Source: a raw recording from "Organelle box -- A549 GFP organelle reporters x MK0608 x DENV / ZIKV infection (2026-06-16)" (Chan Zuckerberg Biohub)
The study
Live human A549 lung adenocarcinoma cells carrying one GFP organelle marker and one mCherry virus reporter are filmed in 3D, uninfected or infected with the virus matching the reporter (dengue or Zika), with the viral replication inhibitor MK-0608 or its solvent DMSO.

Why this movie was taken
It is one of 16 fields of the Zika virus plus DMSO (vehicle) condition, collected for comparison with uninfected and MK-0608-treated wells; it was not chosen for what it shows. Top left: GFP-G3BP1, a stress granule marker (maximum projection, perhaps not the cells' whole depth). Top right: label-free phase, one plane. Bottom left: mCherry pAL17, a Zika translocation sensor; from general knowledge, such sensors are anchored in the endoplasmic reticulum and enter the nucleus once cut by the viral protease. Bottom right: merge, GFP green, mCherry magenta. Four frames, 0, 6, 12 and 18 h after the first; filming began a few hours after virus was added, dose not given. 0.353 µm per pixel. Display contrast is fixed, gamma 0.7; bright parts can saturate. Bleaching, drift and focus are uncorrected, and cells can move, divide or detach unseen between frames.

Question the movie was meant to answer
Do the distributions of G3BP1 and the Zika sensor change over 18 h in virus-exposed, vehicle-treated cells, and if so when and in which cells?

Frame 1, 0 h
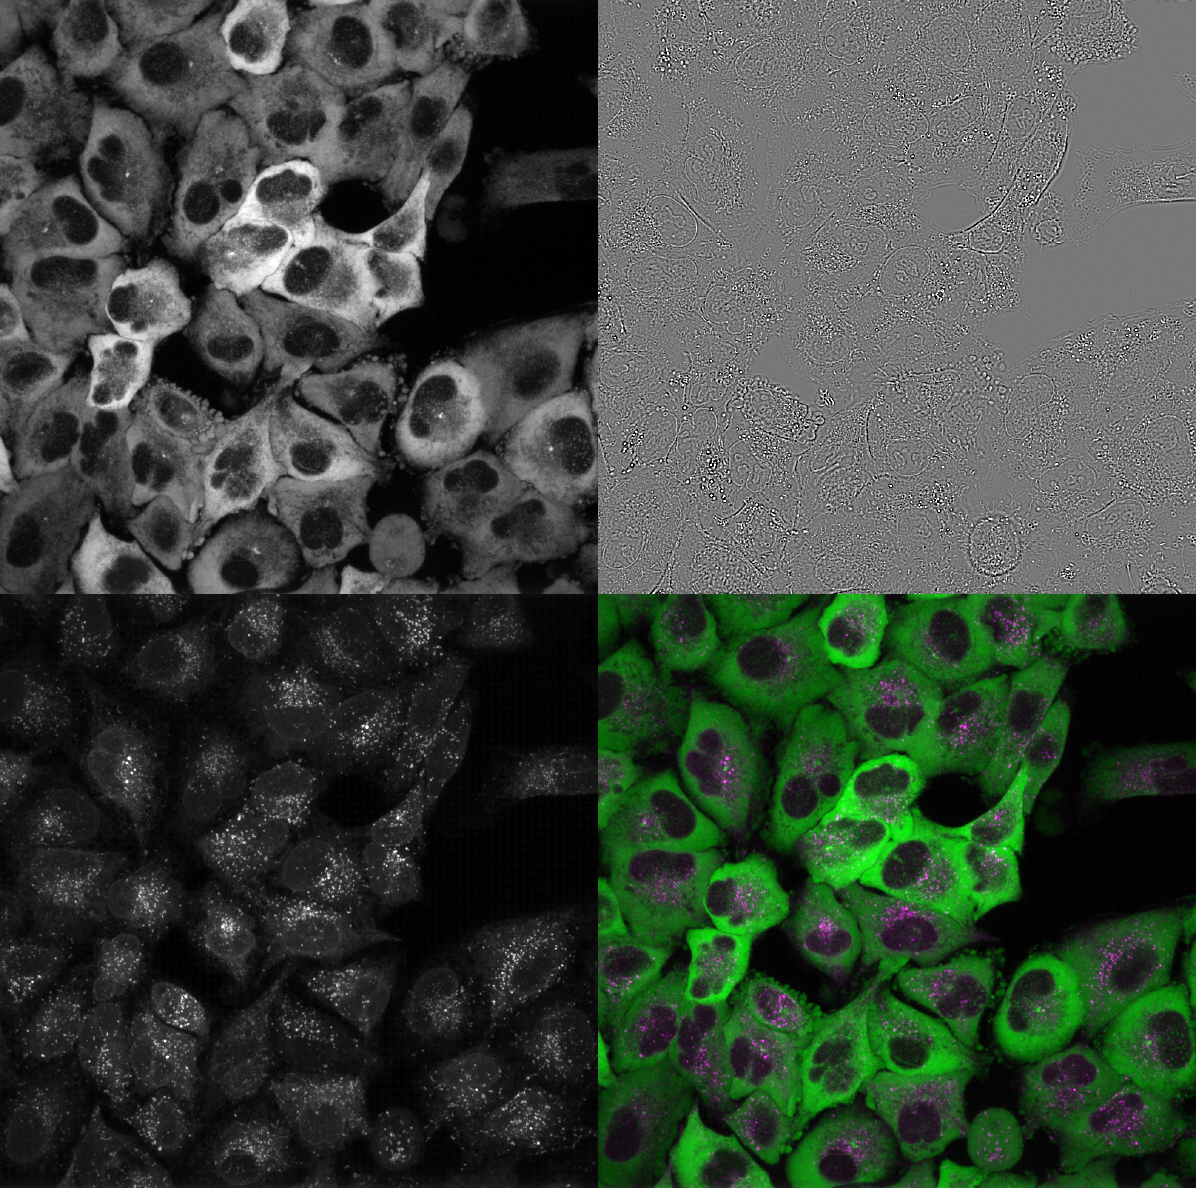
These A549 lung epithelial cells carry two reporters that read different sides of a Zika infection. G3BP1 is an RNA-binding protein that normally stays dissolved in the cytoplasm. When stress stalls translation, it binds the released mRNA and condenses into stress granules; in other work, flaviviruses often suppress this response. The sensor should stay on the endoplasmic reticulum, where Zika replicates, until the viral protease cuts it and frees mCherry to enter the nucleus. With only vehicle present, nothing restrains replication, so the film asks which cells show protease activity and whether their G3BP1 condenses.

At this point the cells show little sign of either response. G3BP1 fills the cytoplasm smoothly and is excluded from the often lobed nuclei, at levels that vary widely between neighbours, probably from uneven reporter expression. Several cells hold one or two small bright spots beside the nucleus, too few to resemble a typical stress granule response. The sensor sits mainly in perinuclear puncta over a dim haze, perhaps because mCherry survives in lysosomes. Some nuclei are faintly outlined, but none is strongly filled, so widespread cleavage is not evident. One rounded cell has G3BP1 throughout, without a dark nucleus: it may be in mitosis or detaching. A few others have blebbed margins. Which cells are infected cannot yet be told.

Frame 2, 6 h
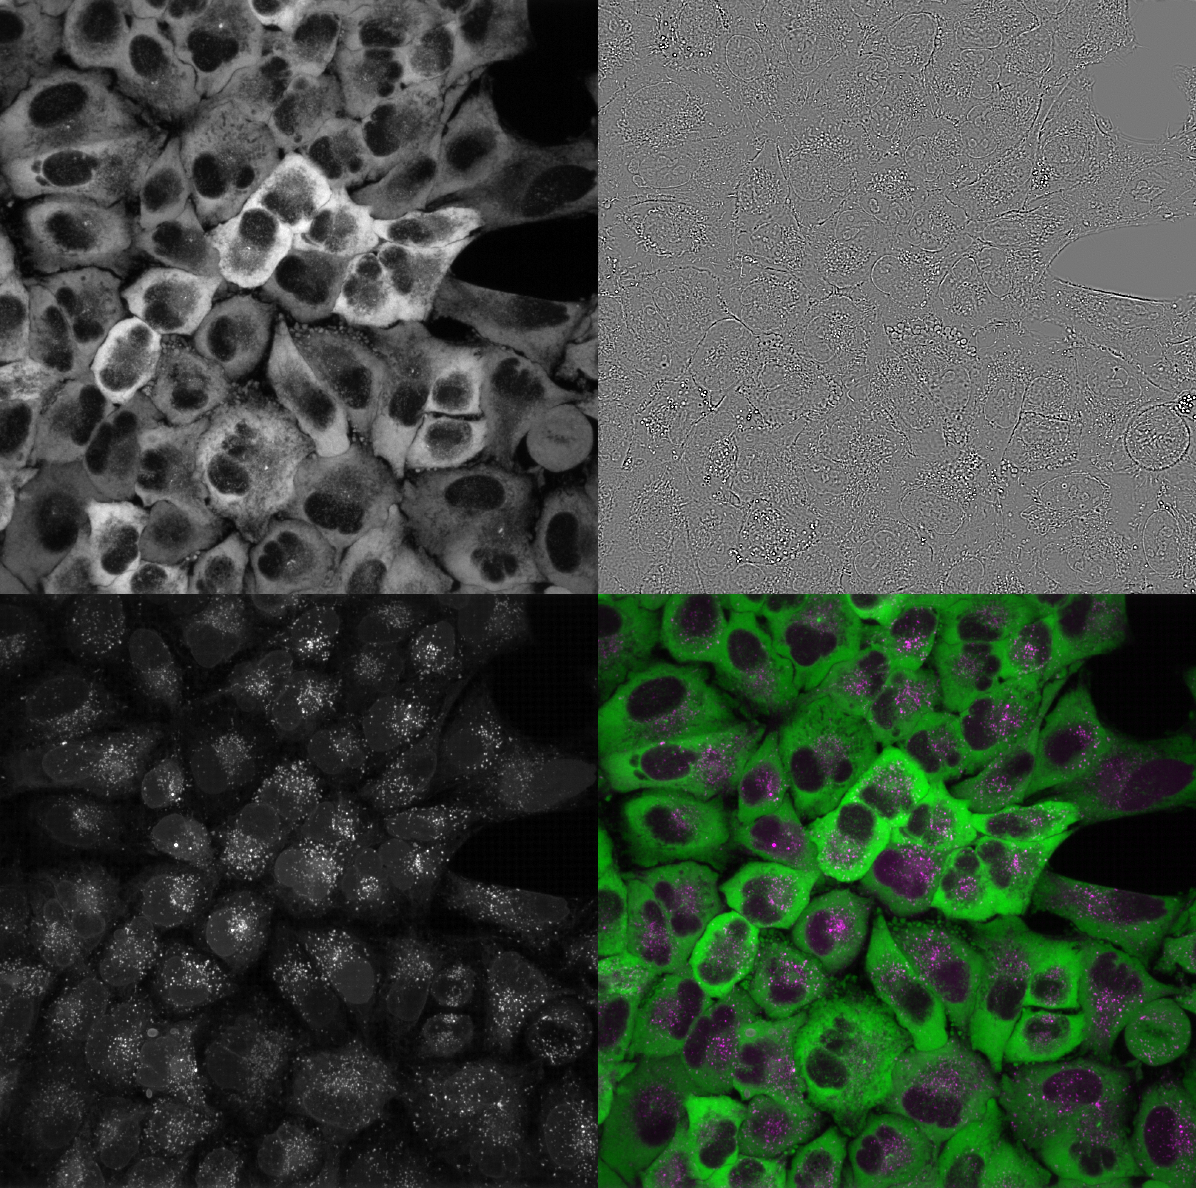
Viral protease may now be active in a minority of cells. The sensor fills some nuclei more evenly and brightly than the surrounding cytoplasm: in a cell just below the central high-G3BP1 cluster, in several others around that cluster and, more faintly, in a spread cell bordering the gap. Cleavage would free mCherry to enter these nuclei, and uninfected cells filmed in parallel show little such filling at this time. The signal is still modest, and uneven expression or cell thickness could contribute, so no single cell is proven infected. Most other cells keep mainly perinuclear puncta.

G3BP1 has not joined in: it stays diffuse, even around the filled nuclei, with only isolated spots like those of uninfected cells. Either translation is not strongly stalled or granule assembly is blocked; these frames cannot separate the two.

The population is still growing. A matched pair with high G3BP1 sits where one large high-expressor with an intact nucleus was at 0 h, probably its daughters. Another cell has rounded up without a dark nucleus, and G3BP1 and the sensor are both thinned in a band across its middle, so it is probably in metaphase. Cells have also spread into the gaps, closing much of the sheet.

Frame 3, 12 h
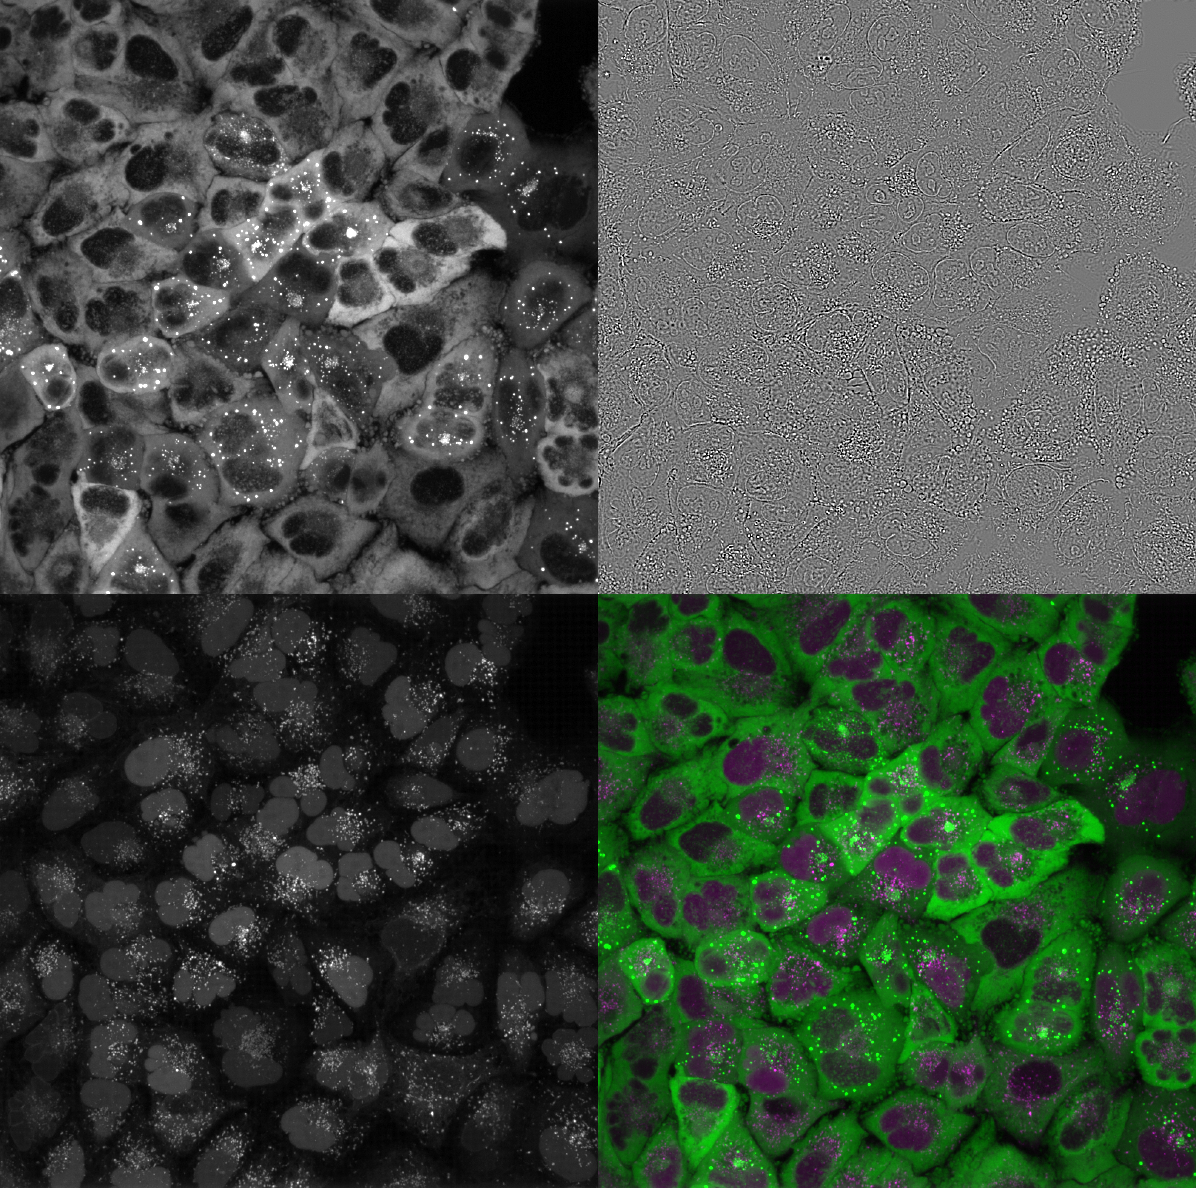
Zika protease now appears active across much of the sheet. The sensor fills most nuclei well above the surrounding cytoplasm, typically about threefold, while the cytoplasmic haze fades around many of them, as expected if mCherry is being cut from the endoplasmic reticulum. Slow background accumulation is unlikely: nuclei in uninfected fields filmed in parallel stay near the level of their cytoplasm, and with MK-0608 far fewer nuclei have filled.

G3BP1 has condensed in roughly a third of the cells, forming scattered round foci about 1 µm across plus, in many, a tight cluster of finer ones beside the nucleus. Uninfected cells show none. The cytoplasm of these cells often looks dim, but the foci hold only a few percent of the measured signal (a minimum, because they saturate), and the cell below the central cluster was already dim before its foci formed. Low G3BP1 is thus not good evidence of transfer into foci. That cell's nucleus had filled by 6 h, so there the sensor responded first. Many filled nuclei still sit in smooth G3BP1, including the brightest neighbours, so neither nuclear sensor nor high expression is sufficient.

Viral double-stranded RNA is a likely trigger, by two routes. PKR or PERK could stall translation and make stress granules; eIF2α is phosphorylated in 30–40% of Zika-infected A549 cells by 24 h in other work [PMC13288479]. RNase L could instead yield small, round G3BP1 bodies, the only form A549 cells make after a double-stranded RNA mimic unless RNase L is removed [PMC7008361]. The small round shape fits the second but cannot settle it. The lack of foci at 6 h was therefore a delay in these cells, not a lasting block.

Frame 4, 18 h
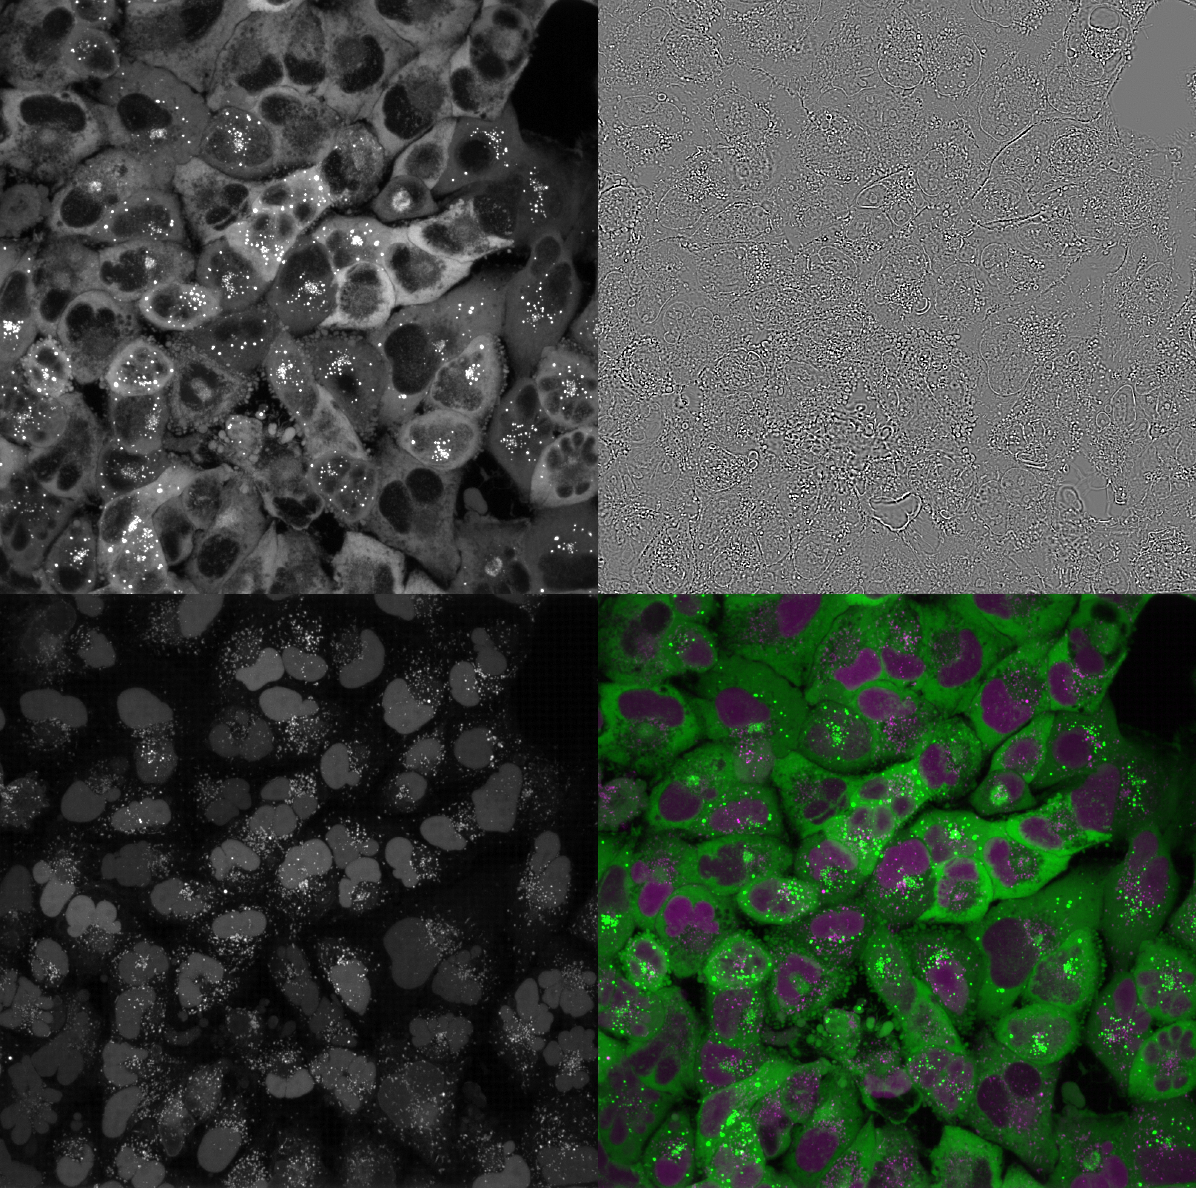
Infection now appears to be both spreading and damaging the sheet. More nuclei are strongly filled, and the cytoplasmic haze of sensor has faded further, as if much of the anchored pool has been cut. In the spread cell with a large nucleus beside the high-G3BP1 cluster, the sensor was barely nuclear and G3BP1 smooth at 12 h; that nucleus is now moderately filled, and a few foci plus a small perinuclear patch have formed. Both responses thus arose within one interval, so their order here is unknown.

Foci persist in many cells that already had them, including the cell below the cluster, and nearly half of the cells now carry them, often gathered beside an indented nucleus. In a few cells with almost no foci, G3BP1 instead forms one compact mass in the hollow of a crescent or ring-shaped nucleus. Zika builds a toroidal replication compartment around the centrosome in other cells [PMC13517270], and might be reshaping this region, but neither virus nor ER is labelled. Some of the strongest G3BP1 expressors still lack foci despite filled nuclei. Diffuse G3BP1 has also declined across the sheet by about a quarter since 6 h, more than in uninfected fields and more than the foci account for, so its synthesis may have slowed.

Where a large, apparently binucleate foci-bearing cell lay, shrunken, vesicle-like G3BP1 fragments now sit beside fresh gaps, suggesting that cell died, perhaps by apoptosis. Similar fragments appear in a second Zika field but not in uninfected fields filmed the same way, so imaging stress alone is an unlikely cause; virus or antiviral signalling could be. Several neighbours have densely blebbed margins, but blebs were present at 0 h and are not specific.

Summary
These A549 cells report two sides of a Zika infection: sensor cleavage by the viral protease, which should release mCherry into the nucleus, and G3BP1 condensation, which usually follows translation arrest or RNA cleavage. At 0 h G3BP1 was smooth apart from isolated spots, and the sensor was mostly perinuclear puncta without strongly filled nuclei. By 6 h a minority of nuclei had filled modestly while G3BP1 stayed diffuse and some cells still divided. By 12 h most nuclei had filled, and roughly a third of cells held G3BP1 foci. By 18 h nuclear filling was stronger, the sensor's cytoplasmic haze had faded, nearly half of the cells held foci, and diffuse G3BP1 had declined. One foci-bearing cell had apparently broken up, leaving gaps. Uninfected fields showed neither response over the same 18 h, and with MK-0608 both were delayed and confined to fewer cells, so both probably depend on viral replication. Probably protease activity came first, and sensing of viral RNA through PKR or RNase L then drove condensation, but neither pathway was measured. Death probably reflects virus or antiviral signalling rather than imaging alone.

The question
Largely answered. Both distributions clearly change. The sensor first appears nuclear in a minority of cells at 6 h, in most at 12 h and more strongly at 18 h; the typical nuclear level rises from about that of the cytoplasm to three to four times it, while uninfected nuclei stay near one. G3BP1 foci first become common at 12 h and extend to more cells at 18 h; a second field of the same well follows the same course. In the cell below the central high-G3BP1 cluster, the nucleus filled by 6 h and foci followed by 12 h; in the spread cell beside that cluster, both arose between 12 and 18 h. Many filled nuclei lie in cells with smooth G3BP1. Six-hour gaps hide exact onset and make some cell matches uncertain. With one well per condition, attribution to Zika is strong but not independently replicated.

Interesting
1. Neighbours with similarly filled nuclei differ in G3BP1: some form foci while some strong expressors stay smooth at 18 h. They may differ in viral RNA load, PKR or RNase L activity, or viral suppression. The difference is clear, its cause unknown. Frequent imaging, then staining the same cells for double-stranded RNA and phosphorylated eIF2α, would test this, as would PKR or RNase L knockouts.

2. Foci take two forms, scattered round bodies about 1 µm across and tight perinuclear clusters. They may be distinct condensates, or one kind gathered near the centrosome. The small round bodies resemble RNase L-dependent bodies, which differ from stress granules in other A549 work [PMC7008361]. I am fairly confident of the patterns, not their identity. Staining for eIF3, polyadenylated RNA and ER would help, as would cycloheximide, which usually dissolves stress granules.

3. By 18 h some sensor-filled nuclei look indented or ring-like, and in a few cells the hollow holds a compact G3BP1 mass. The site matches where Zika builds a toroidal replication compartment around the centrosome [PMC13517270] or an aggresome-like cluster in A549 cells [PMC13288479], but G3BP1 might simply fill the space. Confidence is low, because lobed nuclei were present at 0 h and in uninfected cells. Nuclear shape should be compared in 3D across all wells, with lamin, ER and viral NS3 staining.

